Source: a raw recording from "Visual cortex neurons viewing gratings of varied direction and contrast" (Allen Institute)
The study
Two-photon imaging of primary visual cortex (VISp), 128 µm deep, in an awake head-fixed female mouse (Snap25-IRES2-Cre with Oi4 jGCaMP8s-RiboL1) shown gratings in a 63 min session. Three windows of one field were drawn at random: two with gratings, one control without.

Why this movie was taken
It samples the varied direction and contrast block, from 11.1 min. Neurons of all classes carry a ribosome-tethered, cell-body targeted calcium sensor (grey, brighter with activity). One panel, 0.78 µm per pixel (about 400 µm across), 214 frames about 0.28 s apart, 0 to 59.72 s. Gratings last 2 s with 1 s gaps. Onsets (s: direction, contrast): 0.7: 225°, 80%; 3.7: 45°, 80%; 6.7: 180°, 10%; 9.7: 90°, 5%; 12.7: 270°, 5%; 15.7: 135°, 10%; 18.7: 180°, 5%; 21.7: 270°, 10%; 24.8: 225°, 10%; 27.8: 0°, 10%; 30.8: 270°, 80%; 33.8: 180°, 20%; 36.8: 0°, 5%; 39.8: 225°, 20%; 42.8: 0°, 20%; 45.8: 225°, 20%; 48.8: 270°, 80%; 51.8: 180°, 20%; 54.8: 270°, 10%; 57.8: 0°, 80%. Motion- and crosstalk-corrected frames were averaged in threes and blurred 2 px; gamma 0.7 makes brightness nonlinear. Running speed is not included.

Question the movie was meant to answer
Does the brightness of cells change over the minute, where, and does any change relate to grating timing, direction or contrast?

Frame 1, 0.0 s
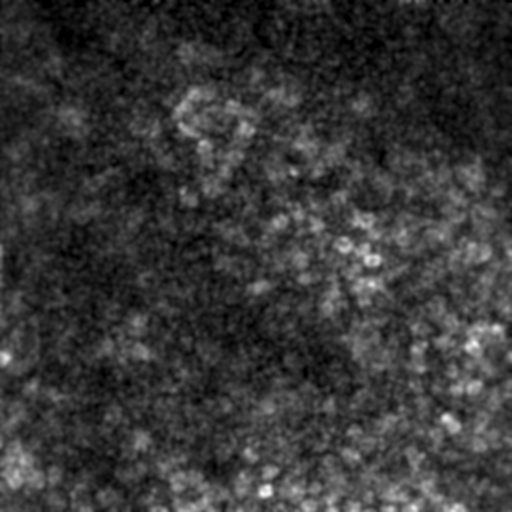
Layer 2/3 neurons of mouse primary visual cortex, most likely in its upper part at this depth, are being filmed just before a grating appears, so this frame samples ongoing activity plus resting sensor fluorescence. Snap25-Cre drives jGCaMP8s in excitatory and inhibitory neurons alike. When a neuron spikes, calcium enters through voltage-gated channels, binds the sensor and raises its fluorescence within tens of milliseconds; the signal then decays over several hundred milliseconds, so it reports recent firing. Ribosome tethering keeps the sensor in somatic cytoplasm, which explains why a few neurons right of centre appear as rings about 10–15 µm wide around darker nuclei.

In other work, mouse V1 excitatory cells are often tuned to direction and mixed "salt-and-pepper", many inhibitory cells are more broadly tuned, and responses generally grow with contrast; running and arousal also change gain. The varied directions and contrasts probe these dependencies.

At present only scattered somata stand out, mainly right of centre and along the lower edge, over dim neighbours. One frame cannot separate firing from high expression or better focus. The dark regions may be vessel shadow, weak expression or few cells in the plane. The 225°, 80% grating arrives at 0.7 s and provides the first test.

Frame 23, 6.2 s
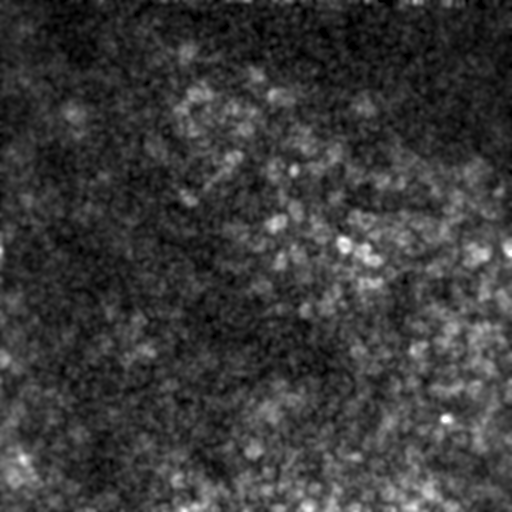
Subsets of neurons fire together in bouts that do not start with the first two high-contrast gratings. The lower-edge soma that was brightest before any stimulus stays active on and off until about 2.0 s, settles by 2.2–2.8 s, then roughly doubles again at 3.6 and 4.8 s. Two somata above the lower-right pair follow a similar course, and a lower-left soma more than doubles at 3.1–3.4 s. This second bout begins in the gap before 45°, so ongoing network activity probably started it, though 45° may have prolonged it.

The pair's upper member flickers at 2.2–2.5 and 3.4 s before brightening for longer at 5.0–5.6 s, so a specific fit to 45° is weak. A dim neuron about 60 µm above the small cluster right of centre is a better candidate for visual drive: it flares at 2.2 and 5.3 s, each 1.5–1.6 s into a grating, although it also brightens at 6.2 s.

Near 3.4 and 6.2 s the whole field, dark regions included, is briefly about 15% brighter. Both moments fall in gaps, so this is not a grating response and it exaggerates the brightness of neurons in the small cluster at 6.2 s.

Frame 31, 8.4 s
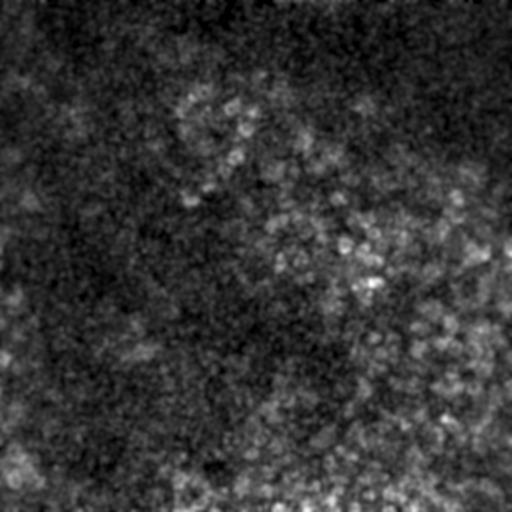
The population gives no clear field-wide response to the faint 180°, 10% grating that began at 6.7 s; the main trend is decay of earlier activity. The lower-right neuron that brightened during the 45° grating drops by 6.4 s, before the new stimulus, and stays above its neighbours at a lower, fluctuating level. This fits calcium clearance after firing stops, perhaps with some continued spiking or high resting fluorescence. The neuron right of centre settles back to a ring by 6.7 s, while a right-edge neuron fades more slowly, with a further burst at 7.9 s.

The small cluster holds several candidates for a response, each on its own schedule. Its right member brightens just as the grating begins and fades over about a second. A cell beside its lower member doubles at 7.9–8.1 s, 1.2–1.4 s into the grating, and has nearly cleared by 8.4 s, when the lower member itself rises by about half. The staggered timing argues against a shared gain change, but weak drive at low contrast and spontaneous firing remain indistinguishable in one trial.

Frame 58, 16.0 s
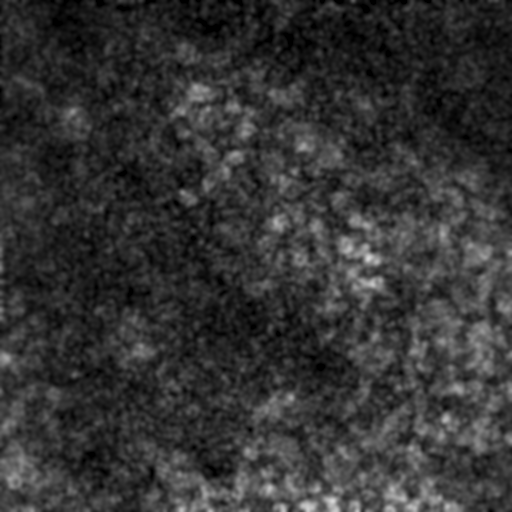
The population stays mostly quiet through two very faint gratings (90° and 270°, both 5%), apart from one small shared burst around the start of 90° and scattered transients in single neurons. This fits weak visual drive near threshold plus ongoing cortical activity.

A lower-left soma and a neuron near the lower edge stand out at 9.5 s, in the blank gap, so the coming 90° grating cannot have caused their rise. A second lower-edge neuron, right of that one, doubles at 9.8 s, about 0.1 s into the grating, and clears over the next second. A quick onset response is possible, but because its neighbours had already begun, a continuing spontaneous burst is as likely. Two neurons left of centre in the upper field are brighter at 10.9 s, during 90°, and one near the right edge at 13.5 s, during 270°; each fades within a moment or two, so chance firing is as likely as tuning.

The small-cluster neuron that peaked at 8.4 s dims by 10.9 s, then partly recovers at 12.3 s in a gap, which weakens its link to the 180° grating. The lower-right neuron rises again from 14.0 to 14.9 s, late in 270°, so its firing is probably not exclusive to 45°. At 16.0 s the 135° grating is too new to judge.

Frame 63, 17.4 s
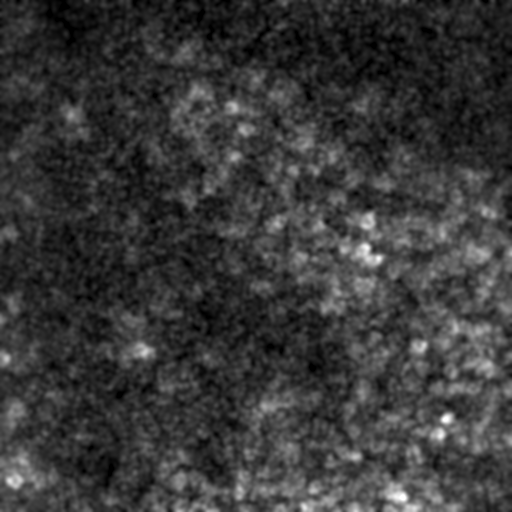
A scattered subset of neurons raises its calcium together late in the 135°, 10% grating, after about 1.4 s with little sustained change. By 17.4 s, 1.7 s after onset, both members of the lower-right pair brighten sharply, along with a ring-shaped neuron above them, a soma near the lower edge and two or three cells in and just above the small cluster right of centre. These cells rise by roughly 40–100%, well above a general brightening of about 10% that also reaches dark regions, so selective firing underlies the change.

The abrupt, near-simultaneous onset fits a brief burst shared by a subset of cells. Weak visual drive could have accumulated to threshold, but the long delay makes ongoing network activity or an arousal change at least as likely. The pair's lower member had been quiet until now, so this is its first clear burst. The upper member has already brightened during 45° and 270° and in blank gaps, so its joining now further weakens a preference for 45° alone.

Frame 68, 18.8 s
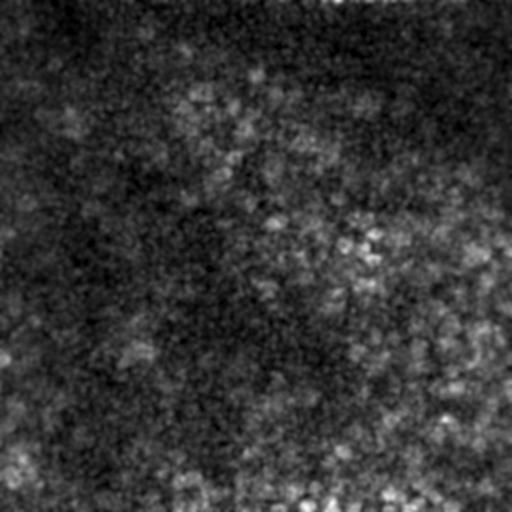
The burst late in the 135° grating was brief, and its signals fall at different times around grating offset at 17.7 s. The ring-shaped neuron, the lower-edge soma and the neuron just above the small cluster have already dimmed by 17.7 s. Both members of the lower-right pair stay bright then, and by 17.9 s one has nearly merged with its neighbours while the other is dimmer but still visible through 18.8 s. These staggered falls over a few tenths of a second fit calcium clearing after short spike bursts that ended at different times. A single focus shift explains the sequence less well, though it could contribute to the one-frame drops.

The cluster shows changing membership: its left ring-shaped neuron is prominent by 17.9–18.2 s, and another at its upper edge stands out by 18.5–18.8 s. An upper-field soma and a lower-edge cell also brighten at 18.5 s, in the blank gap, so the 180°, 5% grating cannot have driven them. Ongoing firing is likely; offset responses or slight tissue movement remain possible.

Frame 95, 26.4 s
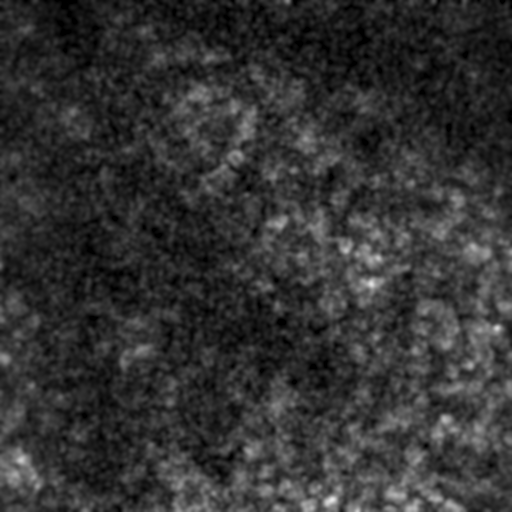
The group that burst late in 135° fires together again just after the next grating begins, and activity then breaks up into single-neuron bursts. At 19.1 s, 0.4 s into 180° (5%), both members of the lower-right pair and two small-cluster cells brighten together. A quick onset response is possible, but a second wave of the burst 1.7 s earlier is at least as likely at this contrast. The cluster cells drop within one frame, while the pair's upper member stays bright to about 20 s. A soma some 25 µm below the pair then bursts from 19.3 to 20.7 s and again late in 270°.

The cluster's left neuron flickers weakly at 21.3 s, returns to rest, then rises from 21.9 s, 0.2 s into 270° (10%), peaks at 22.4 s and clears by 23.8 s. That timing fits visual drive, though one trial cannot exclude chance.

A soma left of the cluster and one left of centre brighten from 23.3–23.6 s, before 270° ends, and a left-edge soma joins by 24.1 s. Late drive and a spontaneous burst both remain possible. A right-edge soma fires at 21.3 s, in the gap. The population stays quiet through the first 1.6 s of 225° (10%).

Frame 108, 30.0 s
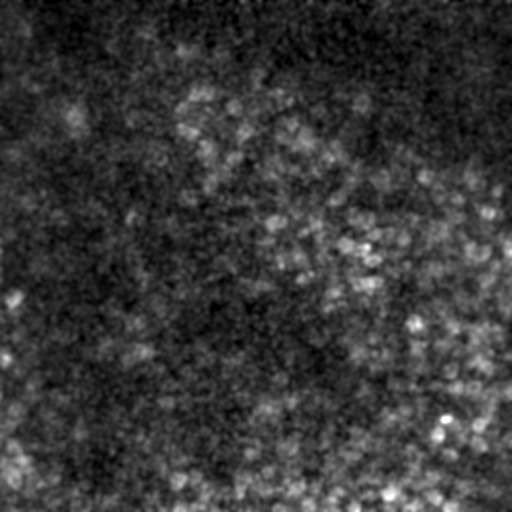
A scattered subset of neurons fires a partly shared burst at the end of the faint 0° (10%) grating, after a stretch in which most of the field was quiet. The exception is a lower-left soma near the bottom edge: it brightens more than threefold at 27.5 s, in the blank gap, and bursts again at 28.6 s before clearing, so 0° did not start its activity.

The upper member of the lower-right pair leads the later burst, brightening by 29.2–29.4 s, about 1.5 s into the grating. By 30.0 s, just after offset, its partner has joined, along with a soma above them that nearly triples, one near the lower edge, one at the left edge and a neuron in the small cluster.

This resembles the burst late in 135°, again at 10% contrast and with the pair participating. Recurrence after a similar delay makes slow or offset-related drive somewhat more plausible, but the bursts followed different directions, so shared network or arousal fluctuations remain at least as likely. Many somata also look crisper at 30.0 s, so a small focus shift may exaggerate the recruitment; it explains less well the pair's stepwise rise, which began earlier.

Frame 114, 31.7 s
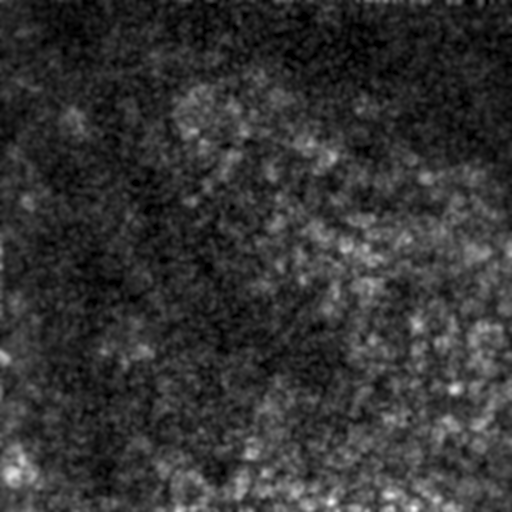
The shared burst at the end of the 0° grating carries on through the blank gap and into the first 0.6 s of the strong 270°, 80% grating, rather than ending with 0°. Between 30.0 and 31.4 s about 15–20 neurons are active at once, against a usual handful, yet most of the field stays dim. The soma above the lower-right pair that nearly tripled at 30.0 s stays bright until about 31.7 s, as does another to the right of the small cluster. Such long signals imply repeated spikes, since the sensor itself clears within several hundred milliseconds.

Other members fire twice. The pair falls back over 30.3–30.6 s, then its lower member flares at 31.1 s, 0.3 s after 270° begins, and is much dimmer by 31.7 s. The lower-edge soma dims by 30.6 s and doubles again at 31.4 s, and another neuron above the pair is bright from 30.6 s. Fast drive by 270° may have re-excited some of these cells, but the burst was already under way before onset, so ongoing network activity explains most of it. Somata also look slightly crisper at 31.1 s, which may exaggerate the change.

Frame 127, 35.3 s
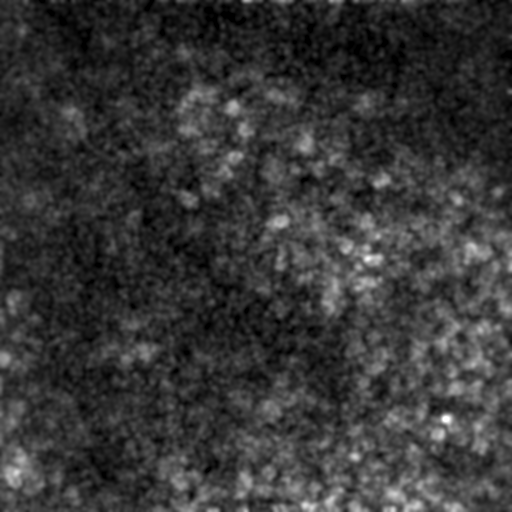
Most neurons keep firing on their own schedules through the rest of 270°, 80% and most of 180°, 20%, but one now repeats the same timing in successive gratings. The neuron about 60 µm above the small cluster doubles at 32.2 s, is near rest by 33.1 s and doubles again at 35.3 s, 1.4–1.5 s into each grating. It flared at almost the same delay in the first two gratings, both at 80%, so late visual drive, without strong direction preference so far, is becoming more likely than chance.

The other activity ignores grating boundaries. The neuron above the lower-right pair fades by 32.2 s as the pair's upper member brightens. That member fires again at 33.4 s, in the gap, and at 34.5 and 35.3 s, so repeated bursts across both directions and the gap are clear. The cluster's right member peaks at 33.1 s, also in the gap. A cell just below the cluster is modestly brighter from 33.6 to 34.8 s, having begun before 180°. The lower-left soma does not build during 270°; it dims but stays visible, suggesting high resting fluorescence.

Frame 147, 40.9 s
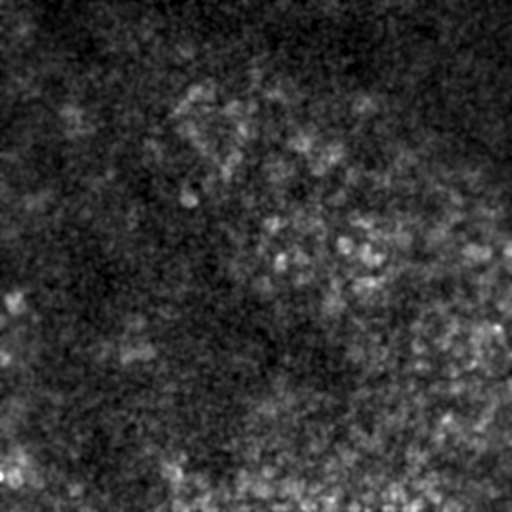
Individual neurons keep firing in staggered bursts through 0° (5%) and the first 1.1 s of 225° (20%), still without a field-wide response. Just after 180° ends, at 35.9–36.2 s, a soma left of the small cluster, one left of centre and a right-edge neuron roughly double together in the blank gap. They are far apart, so a shared network or arousal input is more likely than a local one.

The upper member of the lower-right pair drops by 36.2 s, which fits calcium clearing. It rises again by 39.0 s, just after 0° ends, is bright at 40.1–40.7 s and dims by 40.9 s while 225° is still on, so that grating neither started this run of firing nor sustained it. The cell just below the small cluster is modestly brighter from 36.2 to 37.9 s. A lower-left soma near the bottom edge bursts repeatedly from 36.4 s to the end, across 0°, the gap and 225°.

From 40.7–40.9 s the soma left of the cluster and the one left of centre brighten together again, with one near the left edge. They follow 225° onset by about a second, but their joint burst in the gap at 36 s, and an earlier one at 23.3–24.1 s late in 270° and just after it, make a recurring network event more likely than drive by 225°.

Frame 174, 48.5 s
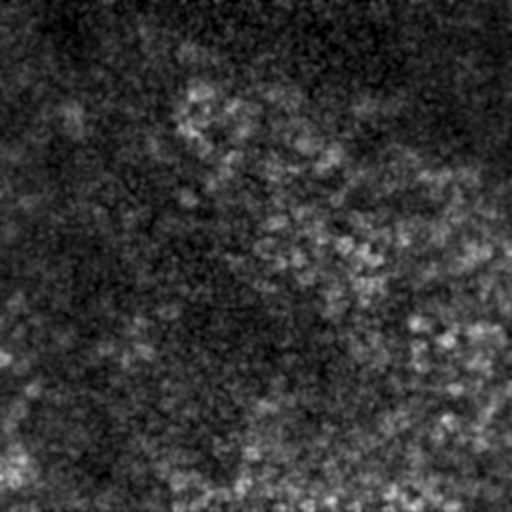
A second shared burst builds around the end of the repeated 225°, 20% grating, and the neurons that were active in its first presentation return only in part. The soma left of the cluster, the one near the left edge and the one left of centre all dim by 42.1 s. In the repeat the soma left of the cluster brightens only at 47.4–47.7 s, about 1.7 s in rather than 1 s, and the other two rise little, so their activity was probably ongoing or variable firing.

The upper member of the lower-right pair rebounds by 42.1 s, after the first 225° ends, dims during 0° (20%), and rises again from 47.1 s, late in the repeat; by 47.7 s its partner joins. At 47.9 s, just after offset, a soma above the pair and one to the right of the small cluster more than double or nearly so, and a second soma above the pair follows by 48.5 s. The same mix of cells burst around the end of 0° (10%), so a recurring network event or offset-related drive is possible; 270° has not yet begun.

The neuron above the small cluster doubles at 44.3 s, 1.5 s into 0°, and rises more weakly at 47.1 s, 1.3 s into the repeat. It also flares once outside that timing, at 42.3 s, in a gap.

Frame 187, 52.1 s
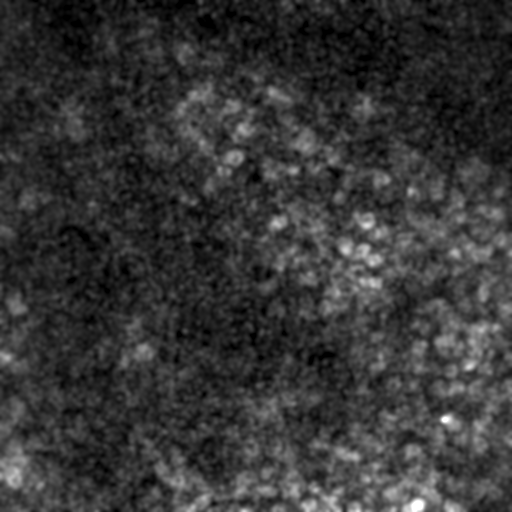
The repeated 270°, 80% grating is accompanied by brief activity early and late in its course, in scattered neurons and again without a field-wide response. At 49.1–49.3 s, 0.3–0.5 s after onset, a lower-edge soma doubles and the pair's lower member brightens. Both flared 0.3–0.6 s into the earlier 270°, 80% trial too, which fits fast visual drive, but each time a shared burst was already under way from the gap. The two somata above the pair were part of it: the right one dims by 49.1 s and the left one weakens after 49.6 s, as expected when calcium clears.

At 50.2 s, 1.4 s into the grating, the neuron above the small cluster doubles, with the pair's upper member. The former also did so at the same delay in the earlier 270°, 80% trial and in several other directions, so late drive at high contrast is now its best explanation. By 50.5–50.7 s a right-edge soma, a lower-left soma, the soma left of the cluster and the one left of centre flare together. The last two have burst jointly in gaps before, so this may be ongoing network activity.

At 52.1 s, 0.3 s into 180° (20%), a lower-edge soma and the pair's upper member brighten. Onset drive is possible, but one trial cannot show it.

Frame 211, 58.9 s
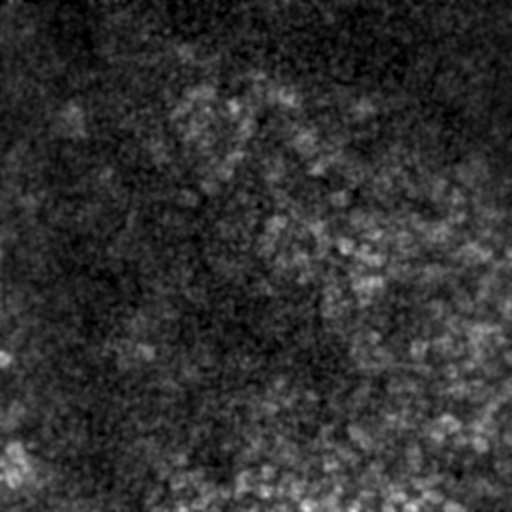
A shared burst fires in the blank gap before the last grating, at 57.2–57.8 s, so 0° (80%) cannot have started it. Two lower-left somata, a soma above the lower-right pair, a small-cluster cell and the lower-edge soma that was active at the very start all brighten within about half a second, some more than twofold. Much the same set burst together in the gap near 3.5 s, which points to a recurring network or arousal event. One lower-left soma decays slowly through 58.9 s, while most others clear sooner.

The small cluster's left neuron gives a hint of repeatable visual drive: it rises from 55.2 s, 0.4 s into 270° (10%), peaks at 55.5 s and is at rest by 56.1 s. The same cell rose just after onset and peaked at the same delay in the earlier 270°, 10% trial, but gave no flare in the 270°, 80% trials, so chance remains possible.

A right-edge neuron fires three bursts, at 53.0, 54.1–54.4 and 55.2–55.8 s, during 180°, in the gap and during 270°. The neuron above the small cluster flares at 56.9 s, just after 270° ends, away from its usual delay. By 58.9 s, 1.1 s into 0°, most of the population is quiet, so high contrast has not driven a field-wide rise.

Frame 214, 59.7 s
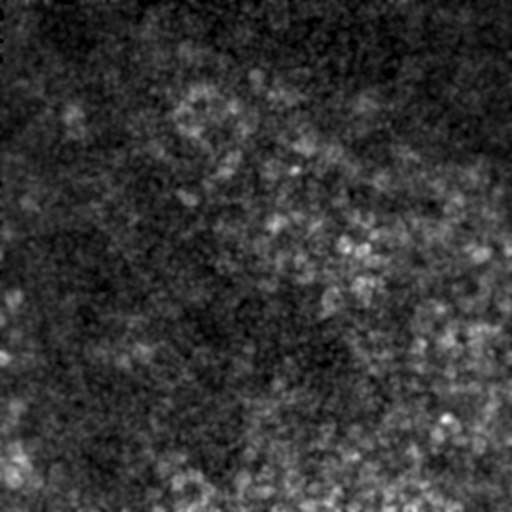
Two neurons brighten together late in the 0°, 80% grating, the first sign of the minute that some firing follows the stimulus. The upper member of the lower-right pair resembled its neighbours at 58.9 s, flares by 59.2 s, 1.4 s after onset, and dims gradually through 59.7 s, as expected when calcium enters with spikes and then clears. The neuron above the small cluster rises by about three quarters at the same moment. That neuron has now brightened 1.4–1.6 s into all five 80% gratings, which covered four directions, and more variably into three of the five at 20%, with no clear flare at that delay at 5 or 10%. Late, contrast-dependent drive with little direction preference is the simplest reading, although it also flares a few times outside that timing. The pair member shares the delay but bursts around many gratings and in gaps, so ongoing activity also drives it.

A soma just above the pair flares at 59.2 s and has faded by 59.4 s. At 59.7 s two small-cluster cells and a tiny upper-field spot stand out.

Across this minute, brightness changes in scattered cells, mostly in the right and lower field, often in shared bouts and without a field-wide response. Direction tuning would need many repeats.

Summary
Layer 2/3 neurons of all classes report recent firing here: spikes admit calcium, which brightens the cell-body sensor until calcium is cleared. Over the minute, scattered neurons fire brief bursts on a dim, largely stable background, without a field-wide grating response. About five neurons are active at a time, but shared bouts recruit 10–20, while most stay dim: at the start and in the gap near 3.5 s, at 5.0–6.7 s, late in 135°, 10% (17.4 s), from the end of 0°, 10% into 270°, 80% (30.0–31.4 s), around the end of 225° (47.4–48.8 s) and in the gap before the last grating (57.2–57.8 s). Several began in gaps, and similar bouts occur in a grating-free window of this field, so ongoing network activity explains most of them. In other work too, V1 ensembles active spontaneously are also active during visual stimulation [PMC8376248]. Individual signals fall at different times, as expected if calcium clears after separate spike trains. One neuron about 60 µm above the small cluster instead follows the gratings. Short whole-field brightening and slight focus shifts exaggerate some changes.

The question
Yes for change, mainly in the right and lower field; only sparsely for gratings. The neuron above the small cluster brightens 1.4–1.6 s into all five 80% gratings (2.2, 5.3, 32.2, 50.2, 59.2 s; four directions), less reliably at 20% (35.3, 44.3, weakly 47.1 s), and not clearly at that delay at 5–10%. The same timing recurs in a second grating window, strongest at 80% and weaker at 40%, and the cell never flares in the grating-free window. The pair's upper member shows a weaker tendency at this delay but also bursts without gratings. The population as a whole shows no onset-locked rise at any contrast, and no direction preference is established. Few repeats, nonlinear brightness and missing running data leave weak tuning in other cells unresolved.

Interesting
The neuron above the small cluster responds late, to several directions, and more at high contrast. It could be a broadly tuned inhibitory neuron, or an excitatory cell driven when a particular grating phase reaches its receptive field. Grating-locking is fairly certain; its class is unknown. Matching it to mFISH, if available, and session-long contrast and phase curves would test this.

Four widely spaced neurons (left of the cluster, left of centre, left edge, right edge) brighten together repeatedly, as at 23.6, 36 and 50.6 s, and stay correlated in the other two windows, including the one without gratings. A shared arousal or running input is likely; regressing their traces on running and pupil size would test it.

The cluster's left neuron rose 0.2–0.4 s into both 270°, 10% gratings (peaks 22.4, 55.5 s) but not at 5 or 80%, perhaps because strong contrast recruits suppression. Confidence is low: there were two trials, the second window showed no rise to 270° at 5 or 40%, and the cell also flared to other stimuli. Contrast-response curves over many repeats would test it.

